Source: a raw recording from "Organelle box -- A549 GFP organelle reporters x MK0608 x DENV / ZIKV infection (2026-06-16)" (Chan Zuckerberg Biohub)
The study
Live human lung adenocarcinoma cells (A549), each well with one GFP organelle marker and one mCherry virus reporter, are filmed with or without dengue or Zika virus, and with MK-0608, which blocks viral genome replication, or its solvent DMSO.

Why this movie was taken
It is one of 9 fields of well B3, uninfected with 30 µM MK-0608, a drug-only control for the DMSO and dengue wells; fields may overlap. Top left: GFP-G3BP1, a stress granule marker (maximum projection, perhaps not the cells' whole depth). Top right: label-free phase, one plane. Bottom left: mCherry pAL40, a dengue infection sensor; from general knowledge, such sensors are anchored in the endoplasmic reticulum and move into the nucleus once cut by viral protease. Bottom right: merge, GFP green, mCherry magenta. Spinning-disk confocal, 0.353 µm per pixel. Four frames, at 0, 6, 12 and 18 h after the first; cells can move, divide or detach unseen between them. When the drug was added is not stated. Contrast is fixed (gamma 0.7; brightest parts can saturate); bleaching, drift and focus are uncorrected. It was not chosen for what it shows and may be uneventful.

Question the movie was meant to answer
Without virus but with the drug, how do the G3BP1 signal, the sensor signal and the cells look over 18 h, and does anything change?

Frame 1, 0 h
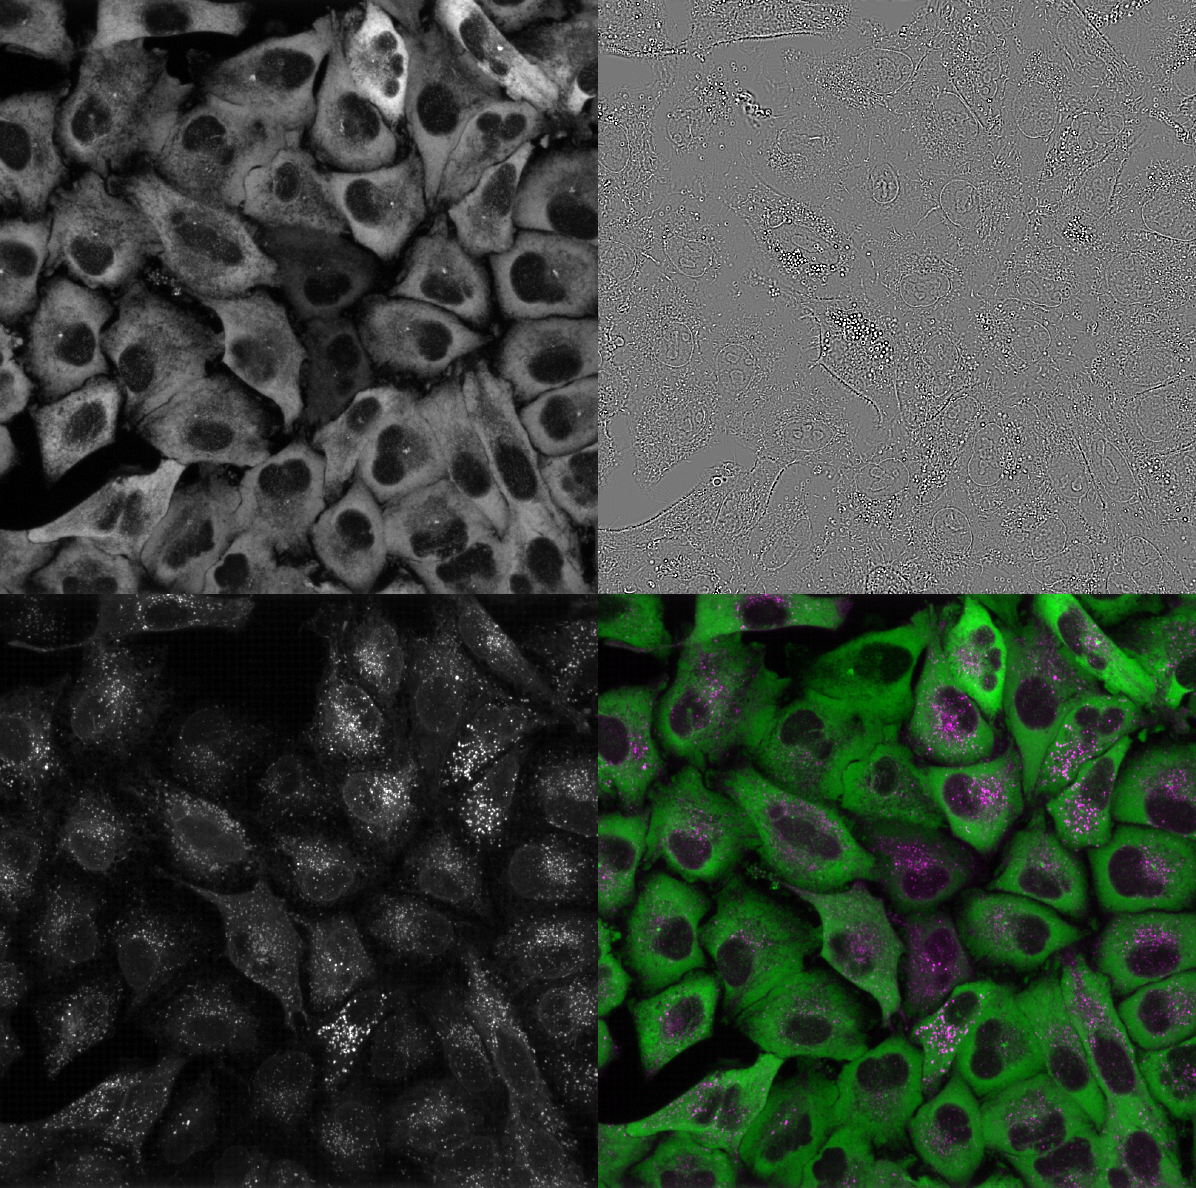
These A549 cells carry two reporters that answer different questions. G3BP1 is a cytosolic RNA-binding protein. When stress stalls translation and mRNAs come off ribosomes, it condenses with them into stress granules. The dengue sensor should stay anchored in the endoplasmic reticulum unless viral protease cuts it and releases a fragment to the nucleus. MK-0608 is an adenosine analogue that cells phosphorylate and viral RNA polymerase incorporates, ending the RNA chain. With no virus present, this well asks whether the drug itself stresses the cells or disturbs either reporter.

At this point the cells look unstressed: they form a spread, nearly confluent layer, and G3BP1 is diffuse through the cytoplasm and excluded from nuclei. Many cells have one or two small bright G3BP1 spots, often beside the nucleus, unlike the many scattered granules of a full stress response; their identity is unclear. Two neighbouring cells at the centre express little G3BP1, yet have ordinary sensor signal.

The sensor gives a faint cytoplasmic haze and perinuclear puncta, with no strong nuclear filling, as expected without protease. The puncta are probably lysosomes, where mCherry resists degradation. Several nuclei are lobed or multiple, perhaps from earlier faulty divisions. Phase-dense droplets crowd a few cells, possibly lipid. Because dosing time is unknown, this may not be a pre-drug baseline.

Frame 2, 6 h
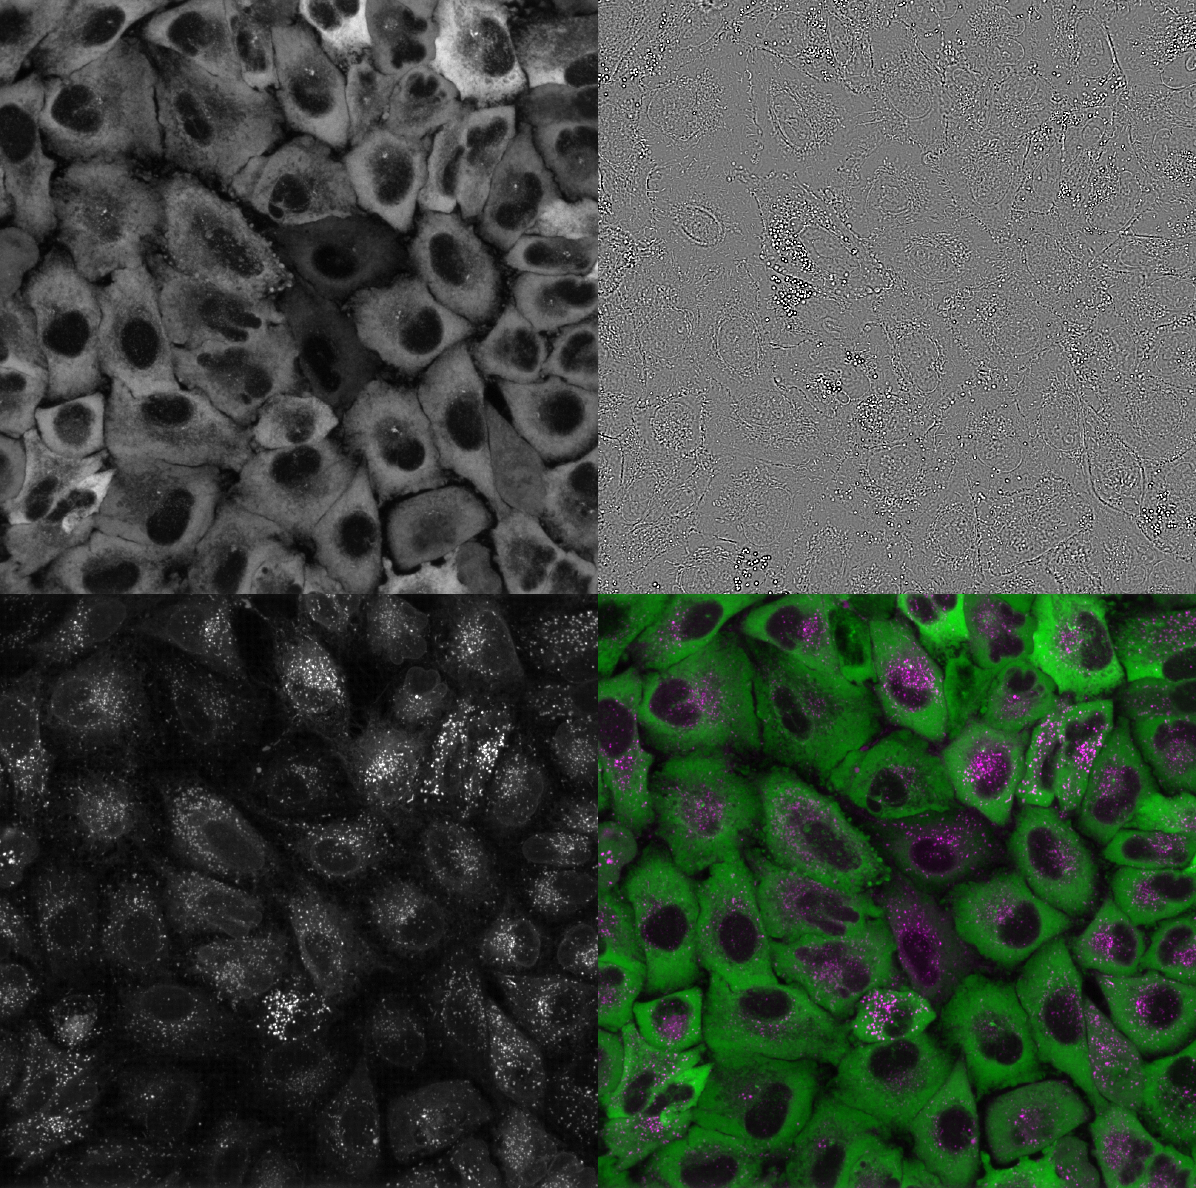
The A549 cells keep spreading and rearranging in the drug without a stress response, and at least one is probably dividing. In the lower part of the layer, one cell has G3BP1 throughout with no clear excluded nucleus, as expected once the nuclear envelope breaks down. Its sensor puncta are scattered instead of gathered beside a nucleus, and phase shows short rods in its middle, probably condensed chromosomes. Cells have also closed the two bare patches, so uncovered area falls from about 11% to 5% of the field. The droplet-rich cell beside the lower G3BP1-poor cell appears to have given way to two neighbours with irregular nuclei and droplets in their area. They are probably its daughters, though that mitosis fell between frames, their G3BP1 level does not single them out, and migration could also explain the pair.

G3BP1 remains diffuse, with only isolated spots, so no widespread granule assembly is visible at this time; a transient episode could have been missed. The sensor stays as haze and perinuclear puncta without clear nuclear filling. Cells crowded with large puncta remain, as do the two G3BP1-poor cells, suggesting stable cell-to-cell differences. The large droplet-rich cell now has small G3BP1-containing blebs, mostly along one edge, perhaps from local retraction.

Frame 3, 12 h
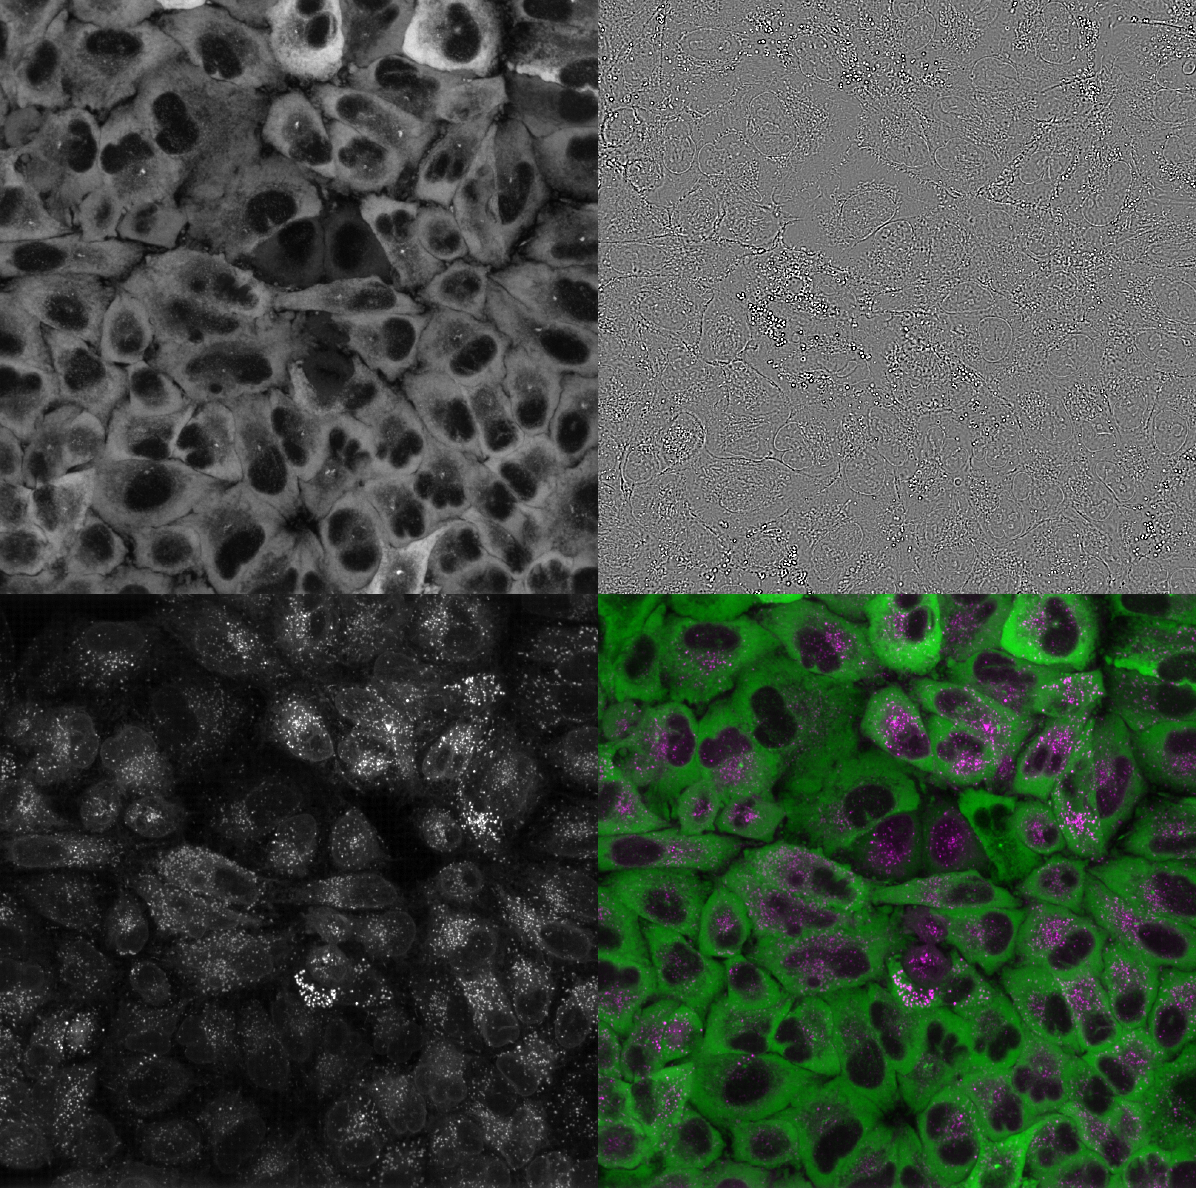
The A549 cells are very probably proliferating in the drug, and the G3BP1-poor cells give the best evidence. Where the upper one lay there are now two side by side, equally low in G3BP1 and similar in size, most likely its daughters. The lower one has become two small G3BP1-poor bodies pressed against the cell with large sensor puncta. A narrow sensor-containing bridge still joins them, and in the larger body G3BP1 is missing only from a slim bar lying across their axis, as over condensed chromosomes. The cell was therefore most likely caught late in division; a fragmenting cell is less likely. The layer also holds more and smaller cells, as expected if host DNA replication continues with MK-0608, though some may have moved in.

The crowding brings no stress response: G3BP1 stays diffuse with only sparse spots, and sensor puncta stay mostly perinuclear without clear nuclear filling. The droplet-rich cell has survived with its blebs less prominent, so they were probably not the start of apoptosis. Near the lower edge, cells crowd in on a small gap that was already present in the earlier frames, so it need not mark a lost cell.

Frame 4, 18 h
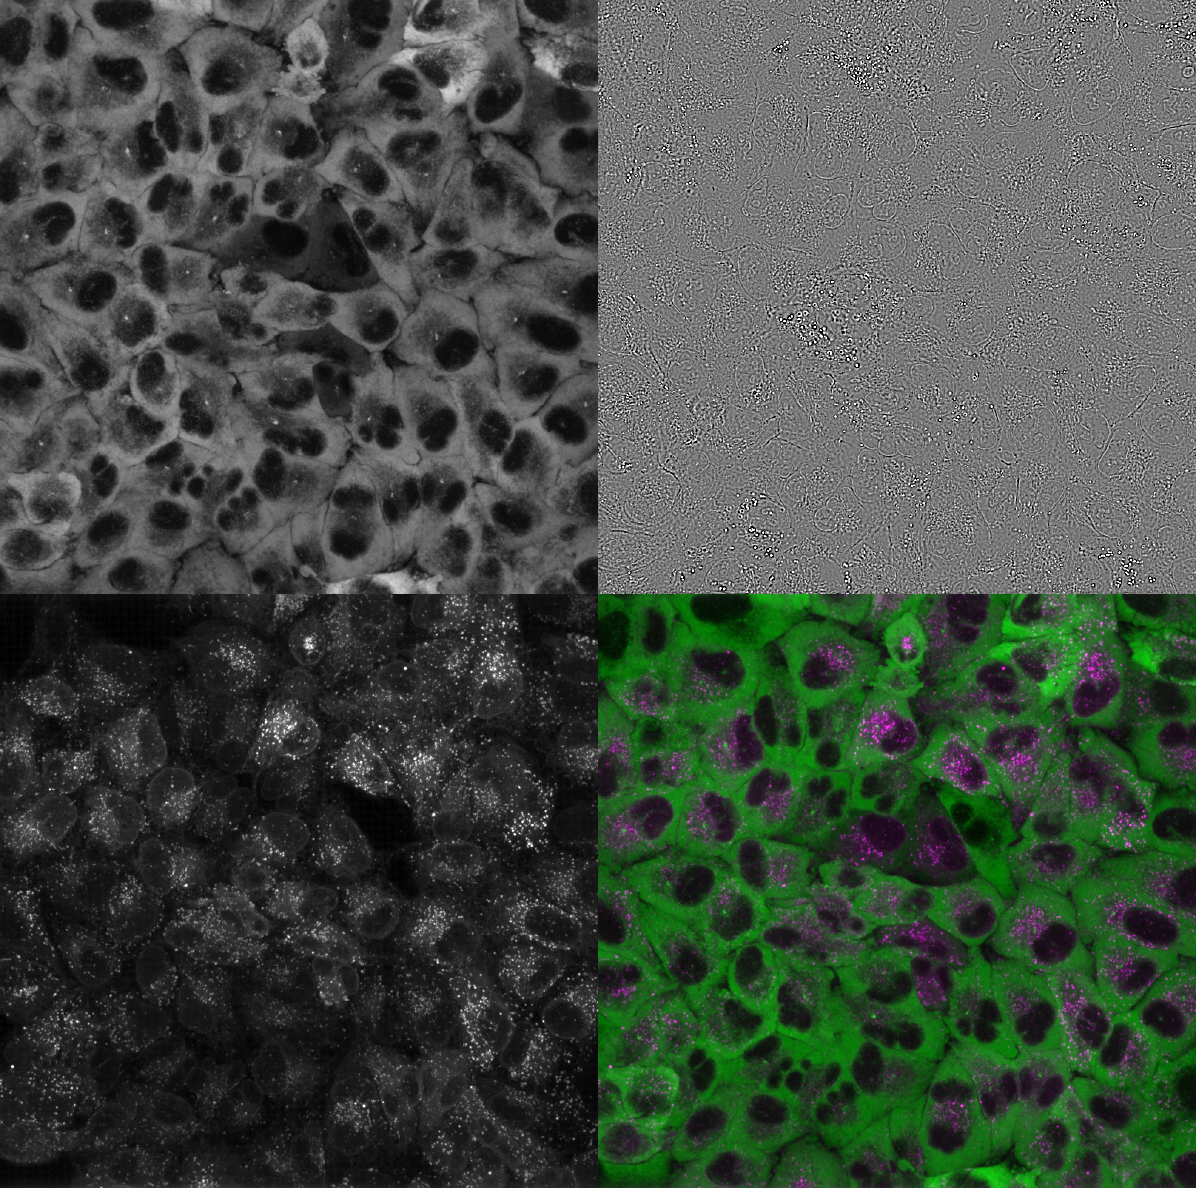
The A549 layer keeps packing, very probably by division, and the last 6 h settle one doubt. Both lower G3BP1-poor bodies are now cells with nuclei that exclude G3BP1 again. One has spread and the other is still compact, with two nuclei outlined by sensor. They were most likely daughters of one division, not a fragmenting cell. The upper G3BP1-poor pair also persists, still touching. Cells have closed the small gap near the lower edge.

The neighbour packed with large sensor puncta is no longer recognisable and may have died, detached or redistributed them; a few large clumps lie at one end of the compact daughter. Near the upper edge, two small touching cells have ragged, blebbing margins. One holds a compact sensor cluster and the other has a faint nuclear outline. They could be dying, or newly divided and respreading; one frame cannot tell. Several cells hold clusters of small nuclei, suggesting faulty mitosis. Similar nuclei were present from the start and also occur in DMSO without virus, so they are no sign of a drug effect by themselves.

G3BP1 stays diffuse with sparse spots. Sensor signal over nuclei stays slightly below that just outside them (median ratio 0.8 to 0.9 at all four times), whereas in a dengue-infected DMSO field the ratio exceeds three by 12 h. At these times, MK-0608 alone provokes neither widespread stress granules nor evident sensor activation.

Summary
G3BP1 normally stays dissolved in the cytosol and condenses with stalled mRNAs under stress. The dengue sensor should stay on the endoplasmic reticulum until viral protease cuts it. At 0 h, the A549 cells formed a spread, nearly confluent layer with diffuse G3BP1, sparse bright G3BP1 spots, and sensor haze with perinuclear puncta, probably lysosomal; the sensor also outlined many nuclei, as expected for a protein in the ER and nuclear envelope. By 6 h, cells had closed the bare patches and one cell was probably in mitosis. By 12 h the upper G3BP1-poor cell had become two, very probably by division. The lower one appeared as two small bodies still joined by a narrow bridge, and by 18 h these were two nucleated G3BP1-poor cells, most likely daughters. The layer kept packing to 18 h, when two small blebbing cells near the upper edge were either dying or newly divided. A neighbour with large sensor puncta was no longer recognisable. Throughout, G3BP1 and the sensor kept their distributions while the cells moved and very probably proliferated.

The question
This movie answers the question partly. In all four frames G3BP1 stays diffuse without widespread granules, and the sensor stays cytoplasmic and punctate. Its median nucleus-to-surroundings ratio holds at 0.8 to 0.9, against more than three by 12 h in a dengue-infected DMSO field, so activation of that size would have been seen. What changes is the layer, which gets steadily denser: distinct nuclei wholly inside the field rise from about 42 to 52, 59 and 69, a rough automatic count in which a multinucleate cell can count more than once. Two uninfected DMSO fields also become denser. Most cells look healthy, so severe toxicity is not evident. The movie cannot show whether the drug slows division, alters nuclei or triggers brief granules: dosing time is unknown, frames are 6 h apart, and a few fields from one well per condition cannot settle a rate. Small brightness changes cannot be judged.

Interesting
1. Lobed or clustered small nuclei are present at every time. Clusters catch the eye at 12 and 18 h, but the lobed share of nuclei shows no steady rise (about 24, 31, 17 and 28%), and two uninfected DMSO fields give a similar 15 to 31%. This favours a trait of this line or shared culture or imaging conditions over the drug. I am confident of the shapes, less of the shares. Counting nuclei per cell with a DNA dye, with and without drug, would test this.

2. The reporters vary independently. G3BP1-poor cells carry ordinary sensor signal, and their probable daughters stay poor, suggesting heritable low expression. Conversely, a cell beside the upper pair at 12 and 18 h has G3BP1 but almost no sensor, so its infection might be missed. I am fairly sure; sorting and regrowing such cells would test inheritance.

3. Many cells hold one or two bright G3BP1 spots, often beside the nucleus, at all times. Similar spots occur in DMSO without virus, so the drug is not needed for them. They could be small granules, aggregates of the tagged protein or centrosome-associated material. Their identity is a guess; staining for PABP, TIA1 and γ-tubulin, plus cycloheximide, which dissolves stress granules, would help.

